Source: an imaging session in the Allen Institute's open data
# Between the pictures: deep visual cortex in a mouse that runs, rests and half attends

In this patch of deep primary visual cortex, five of the six busiest excitatory cells were more active in the blank gaps than during the pictures. Some were tightly timed to the gap, while others fired long bursts that each flash only dented. Which cells were busy depended on the picture and on the animal. One group dominated while the mouse ran. Another took over as it settled, and the tissue then answered each picture with three waves at about 4 Hz. The mouse did not work for water for most of the hour, yet often stopped dead when the picture changed.

## The circuit and the experiment

The cells lay 375 µm below the surface of primary visual cortex (V1), a depth that usually corresponds to upper layer 5. Pyramidal cells there combine input from the thalamus, the upper layers and other cortical areas, and carry much of V1's output. Here 170 excitatory cells, labelled with the calcium indicator GCaMP6f, were imaged 31 times a second in one four-month-old male mouse. A few were probably seen only as a dendrite crossing the plane.

"Activity" below means firing inferred from calcium, which favours bursts and misses many single spikes. The neuropil, the mesh of excitatory axons and dendrites between the cell bodies, gives a second signal that pools local processes and incoming fibres. Its contribution was subtracted from each cell. It began to brighten within 65 ms of a picture appearing and peaked at about 130 ms.

The mouse was head-fixed on a running disc. One of eight photographs, familiar from 18 earlier sessions, flashed for 250 ms, followed by 500 ms of grey. It repeated about a dozen times before another replaced it, and licking at the change earned water. Occasional flashes were omitted. Five minutes of grey screen came before and after the hour-long task, and a repeated 30-second film ended the session.

The mouse worked in two bouts, the first nine minutes and minutes 32 to 40, when it caught 51 of 85 changes. Over the whole hour it caught only 52 of 331. It ran through much of the idle time between the bouts and mostly sat still after minute 43.

## The busiest cells favour the gaps between pictures

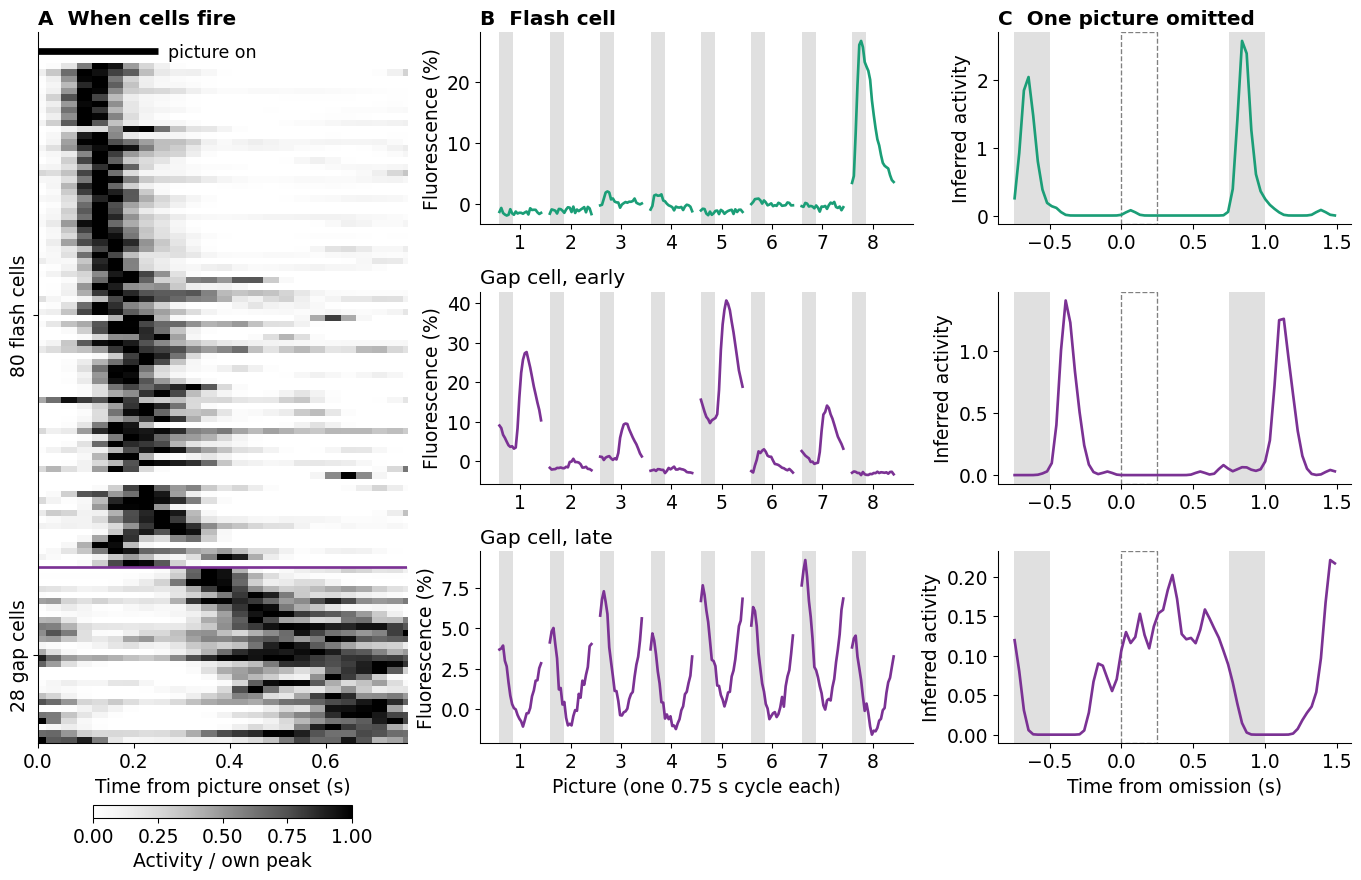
*A: Each row is one cell's response to its best picture, ordered using separate trials. B: Three cells' responses to all eight pictures during running. Shading marks the picture. C: The same cells when a flash is omitted (dashed box).*

**A sixth of the cells prefer the gaps and produce nearly half of the activity.** Eighty cells (47%) fired preferentially during a picture, typically peaking 160 ms after its onset. These flash cells were selective and sparing. In 64 of them only one picture evoked more than half of the best response, and the median cell gave a detectable response to just 5% of showings of that picture. An average flash activated about three of the 170 cells.

Another 28 cells (16%) preferred the grey interval. The typical gap cell was two to three times as active as the typical flash cell. Together they supplied 45% of all activity during the task, against 43% for the far more numerous flash cells. Their peaks were spread from about 110 to 490 ms after the picture vanished, so that some were active in every part of the gap.

The preference was often mild. Three bursting cells supplied about 40% of the gap cells' activity. Their bursts typically lasted two to five seconds, spanning several flashes, and they were only about 1.5 times as active in the gap as during the picture.

Gap firing depended on the preceding picture in 25 of the 28. On held-out trials, the population identified the picture 76% of the time during the flash, where chance is 12.5%. It still managed 45% from the last 400 ms of grey and 28% from the last 230 ms. Lingering calcium in flash cells cannot explain this, because the remaining cells alone reached 38% in the longer window.

**Some early gap cells mark a picture's end, while the latest seem held down by pictures.** Omitted flashes separate the two. Eight gap cells fell to less than a fifth of their usual gap activity when no picture came. Most of these fired too rarely to judge, but two early cells clearly needed something to disappear. Four gap cells more than doubled their activity. The later a cell normally peaked, the more it fired through an omission (rank correlation 0.61).

Only three of the 170 cells rose significantly at omissions, and all three were late gap cells. They were already climbing before the missing picture was due, and the next real picture shut them off. They also fired on the long grey screens when the mouse ran, with no picture to expect. Recovery from inhibition could explain them without any need for surprise. This agrees with electrical recordings in the same kind of task, where cortical firing ramps through an omission without interruption (Nitzan and Buzsáki, 2025).

The early cells probably receive input driven by the picture's removal, or rebound from picture-specific inhibition. The population's trace of the picture fades quickly: identification fell to about 20% during an omitted flash. It looks more like an after-response than a memory held until needed.

## Running and rest use different cells

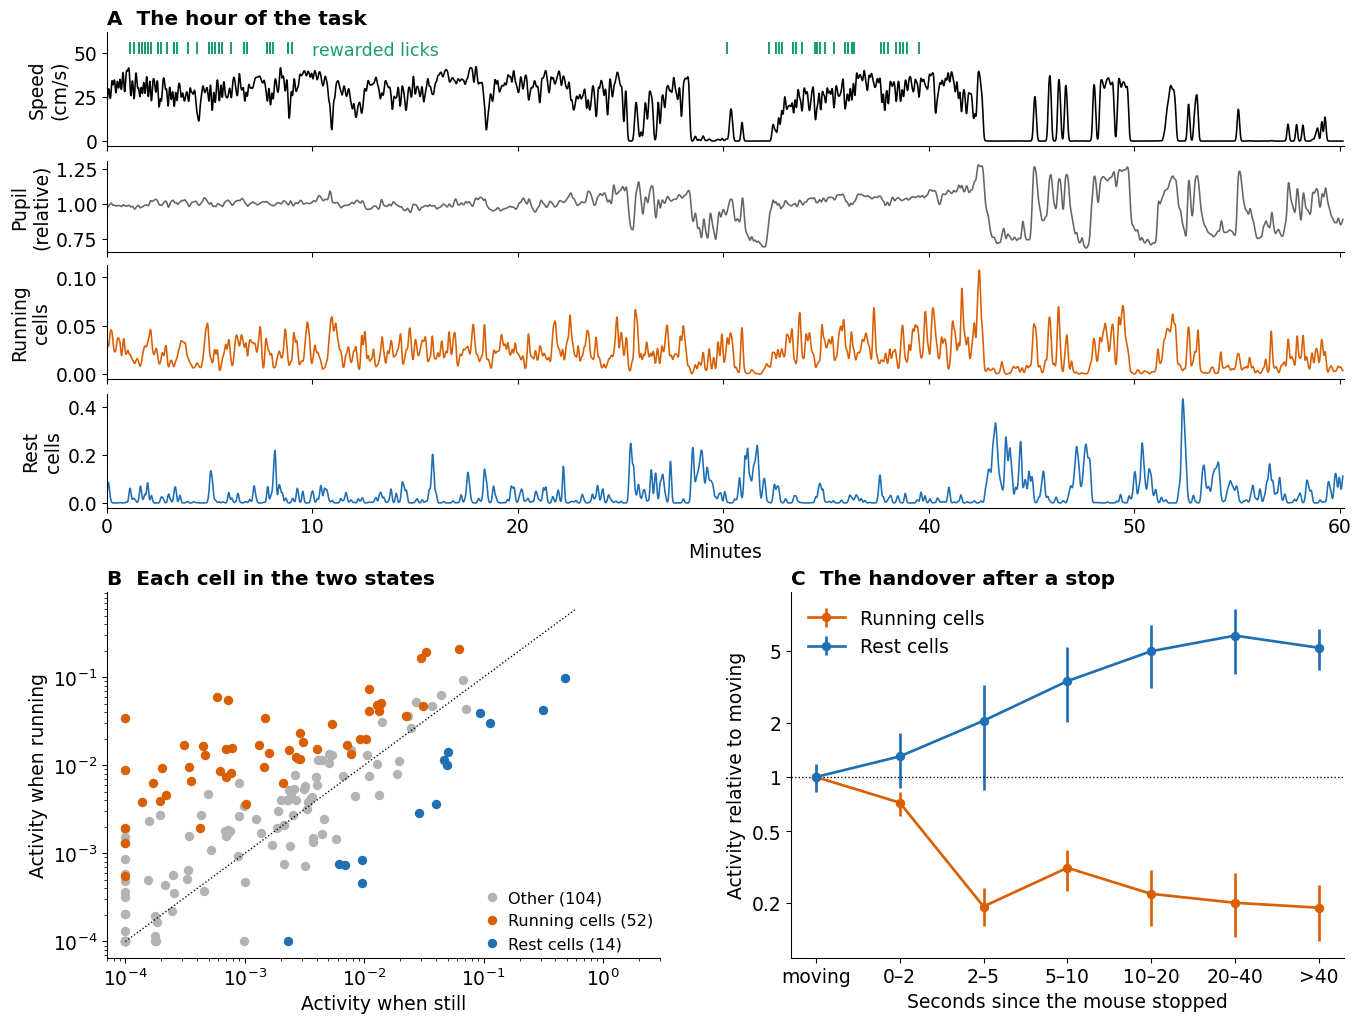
*A: Behaviour and the mean activity of two groups of cells. B: Each cell's activity in the two states, with nearly silent cells placed at the lower limit. C: Activity after the mouse stops, with 95% intervals.*

**Running changes who fires much more than it changes the total.** Summed activity was only 17% higher during running than during stillness, but the median cell doubled its activity. Fifty-two running cells rose significantly, by 4.7-fold as a group. Fourteen rest cells fell to a fifth. The rest cells supplied 59% of all activity in the still mouse and 10% in the running mouse, while the running cells went from 15% to 62%. The balance leaned heavily on two very active rest cells, both among the bursting gap cells, without which running raised the total 1.8-fold.

Running cells included 29 flash cells and 15 gap cells. Rest cells included six gap cells and no flash cells. Running therefore strengthened the response to the picture and changed which cells filled the gap. The population identified the picture on 87% of flashes during running and 54% during stillness.

The two groups kept different time. After a stop, running cells lost about 80% of their activity within two to five seconds. Rest cells took 10 to 20 seconds to approach their full level, following the slow narrowing of the pupil. In the still mouse they were three times as active with a small pupil as with a large one, and running cells showed an equally strong opposite preference. At matched pupil size the rest cells' preference for stillness nearly vanished, whereas running cells kept a 2.9-fold preference for running. Rest cells thus seem to follow low arousal, and running cells both high arousal and movement.

Running cells also rose 2.5-fold in the half second before the disc began to turn, across 27 starts. The pupil was already widening and the brain shifting slightly by then, so this may accompany a change of posture rather than a plan to run.

Stillness came mostly late, but drift does not explain the split. Of 45 active cells with at least a threefold preference in the first 43 minutes, 42 kept its direction afterwards. The split survived matching for eye position. The strongest rest cells also gave similarly sized calcium transients in both states, which argues against their slipping out of focus.

Other work shows that cholinergic axons in V1 signal locomotion and that activating them enhances layer 5 responses (Yogesh and Keller, 2024). That is a plausible source of the running gain. The slow return of the rest cells might reflect the fading of a neuromodulator that suppresses them. Whether the groups are different types of pyramidal cell is unknown.

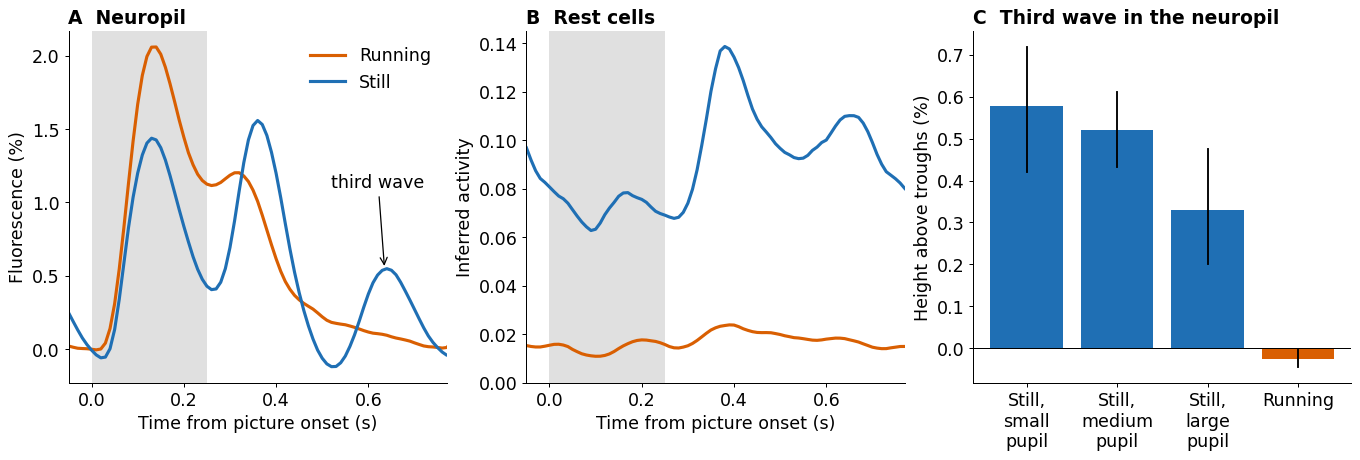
*A, B: The average response to a repeated picture (shaded) during running and stillness. C: The third wave at different pupil sizes, with 95% intervals.*

**At rest the circuit rings at about 4 Hz.** During running, the neuropil answered a picture with one main peak and a shoulder at its offset. During stillness it produced three separate waves, at 130, 360 and 640 ms. The first two follow the picture's appearance and removal. The third arrives almost 400 ms after anything has changed on the screen.

This third wave stood 0.51% above its neighbouring troughs, about a third of the height of the first. It followed all eight pictures and appeared throughout the field. It was absent during running, including running late in the session. A large pupil reduced it to 0.33% but did not abolish it, and sideways brain movement locked to the flashes was negligible. Rest cells fired with the second and third waves, peaking at 380 and 650 ms. The ringing was brief, with no clear fourth wave when the next picture was omitted.

The rhythm did not wholly depend on the flashes. On the plain grey screen, neuropil power at 3–5 Hz was about three times higher during small-pupil rest than during running, although slower fluctuations grew as much. Nearly all the 4 Hz bursts came in one 90-second rest just after the task. A plausible reading is that resting cortex, perhaps together with the thalamus, has a damped resonance. A picture whose onset and offset are 250 ms apart would strike it twice in rhythm. Familiar stimuli are known to evoke oscillations near 5 Hz in mouse V1 (Gao, Lim and Chubykin, 2021). This session had no new pictures, so it cannot show whether familiarity mattered.

## What happens when the picture changes

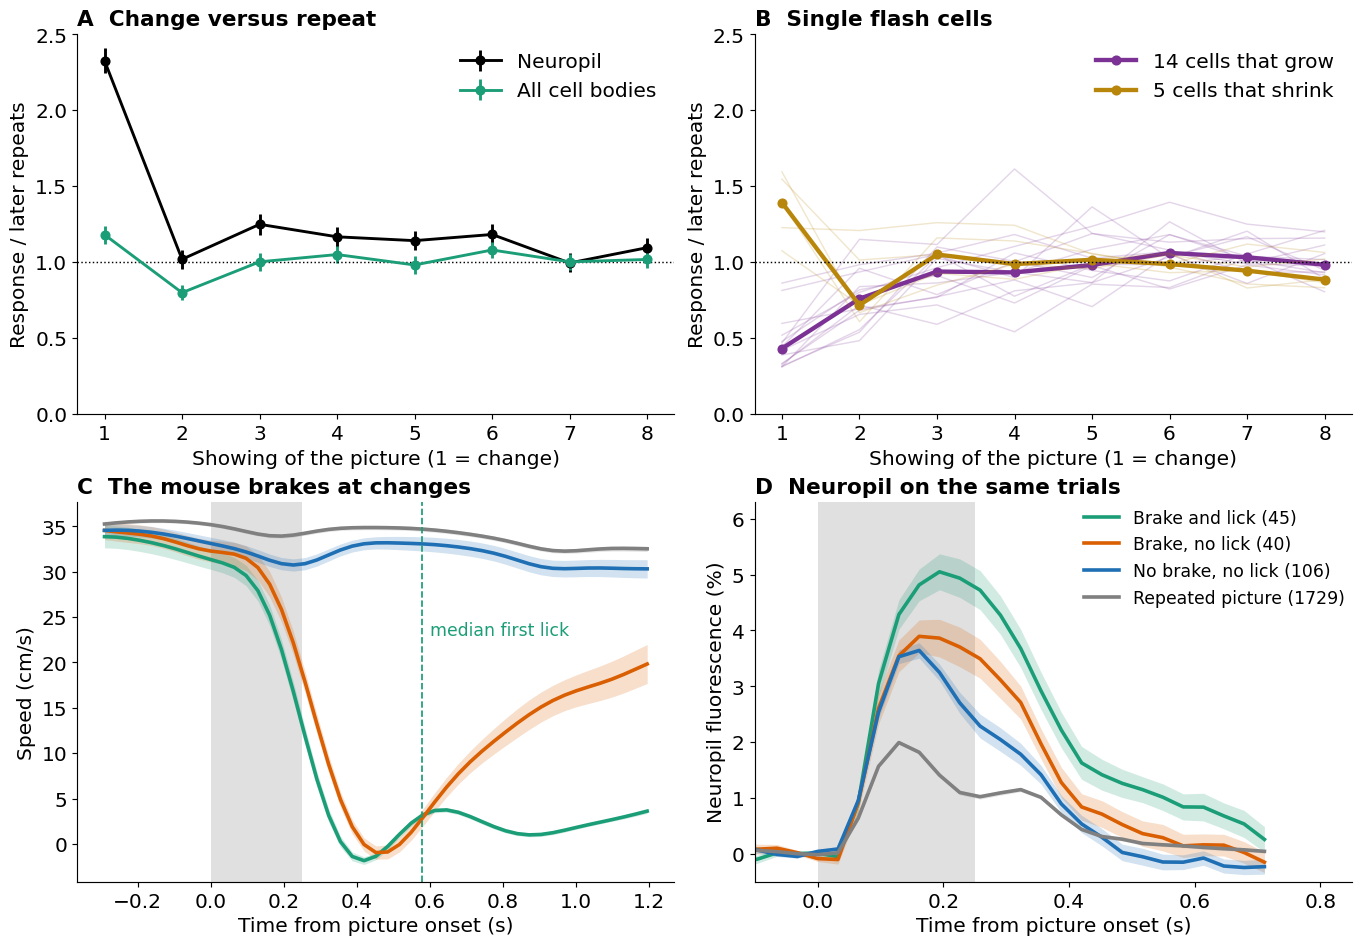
*A, B: Responses to successive showings of a picture, relative to the fifth and later showings. Thin lines are single cells. C, D: Speed and neuropil signal on trials when the mouse was running, with trial counts in brackets and standard errors as bands.*

**A change doubles the neuropil response, while single cells go both ways.** The neuropil response to a changed picture was 2.3 times its response to later repeats, and almost all of the excess was gone by the second showing. The ratio was the same in the still mouse, which almost never licked. A flash after an omission evoked 1.6 times the usual response. Both results fit inputs that weaken with use and recover with time, a mechanism proposed to support this task (Hu and colleagues, 2021).

The cell bodies together responded only 1.2 times as strongly to a change, or 1.4 times when the smallest signals were included. This contrast depends on how much neuropil is subtracted. The dataset's standard activity estimate, which removes much less and discounts sustained signals, gives 2.2.

Among the 30 most dependable flash cells, five shrank with repetition and 14 grew. The growing cells' first response was a median 44% of their later ones, and they reached nearly full size by the third showing. Each cell's tendency held across separate halves of the trials (rank correlation 0.74). Calcium build-up probably exaggerates the growth: from equally low starting fluorescence the first response was 64% of later ones. The standard estimate even reverses the count, with about a dozen dependable cells clearly shrinking and only one growing. Dependable cells are also, by definition, cells that tolerate repetition. Across all 170 cells, under a stricter criterion, 14 favoured the change and four favoured repeats.

A change therefore boosts a minority of cells, most of them already more active than the median cell, while several others seem to build up over the following second or two. Depressing and sensitizing pyramidal cells are known to coexist in V1's upper layers, set by the balance of inhibition from parvalbumin and somatostatin interneurons (Heintz and colleagues, 2022). A guess for this field is that the strong first volley of input also recruits strong inhibition, and that some cells escape only as it weakens.

**The cortex registers changes whether or not the mouse acts on them.** On all 45 successful trials that began at a run, the mouse braked, meaning that it lost more than half its speed. Speed had halved by about 230 ms, well ahead of the median first lick at 580 ms.

Between minutes 10 and 28 the mouse collected no reward from 106 changes. Yet it braked without licking at 34 of the 91 that found it running (37%), against 6.5% of repeated pictures. Braking was nearly all or none, and the mouse soon ran on. Many apparent misses were therefore changes that it had detected. Braking may be the first half of a trained stop-and-lick habit that outlasts interest in the water. In the last 17 minutes it too had gone, occurring at one of 18 such changes.

The local circuit gave little sign of which way the mouse would go. On changes without a lick, the neuropil response averaged 3.5% when the mouse braked and 3.1% when it ran on, against 1.6% for repeats. For a given picture, neither the neuropil nor the summed cell bodies predicted braking on these trials. The cells identified the new picture on 86% of the changes that the mouse ran straight through, and on 78% of successful ones.

One result points the other way: successful trials had a larger neuropil response, 4.4%. However, about half came early in the session, when all neuropil responses were larger. Among trials from the same part of the session, the signal separated braking from running on reliably only after 200 ms, when the movement was under way and shifting the brain. Braking also ranged from 12% to 83% depending on the new picture, and the size of the local response did not explain that ranking. The choice may be made downstream, or draw on more of the visual field than this patch sees, though so few trials could hide a modest local contribution.

## Slow changes across the session

**Over the hour the balance shifts slightly towards the gaps, and a film then spreads activity more widely.** The first picture after five minutes of grey raised the neuropil signal by 10%, the largest of the session's 4,618 flash responses. The response to repeats kept shrinking long afterwards. Between the first 12 minutes and minutes 32 to 42, at nearly equal running speed and pupil size, it fell by 38%. It did not recover when the mouse resumed working.

Over the same span flash cells held steady, with 41 of 80 increasing. Of the 28 gap cells, 21 increased, and the group's summed activity rose by about a third. The field as a whole dimmed by less than 1%, so bleaching is an unlikely cause. However, it drifted sideways, and the gap cells that gained most also tended to brighten at baseline, so a shift of focus may contribute. Habituating input might recruit progressively less inhibition and leave the gap cells freer to fire, but that is a guess.

The film showed that some quiet cells were able to respond. It drove 79 cells at repeatable moments, including 21 of the 62 that had preferred neither flash nor gap. In the still mouse, total activity was 1.5 times that during the task. Half of the film's activity came from 25 cells, whereas 9 to 13 cells supplied half in each five-minute stretch of the task. Motion, variety and lesser familiarity could all contribute.

## What this adds up to

In this one field in one mouse, deep V1 answered a familiar picture with a few selective cells during the flash and a small, busy group after it. Which cells took part, and whether the tissue rang, varied with running and arousal. The change signal persisted when the mouse had stopped working for water. These relationships were measured, while the roles proposed for inhibition, neuromodulators and the thalamus rest on other work or on conjecture. The population was about 1.4 times as active during a picture as between pictures, but the gaps lasted twice as long and held about 60% of its activity.

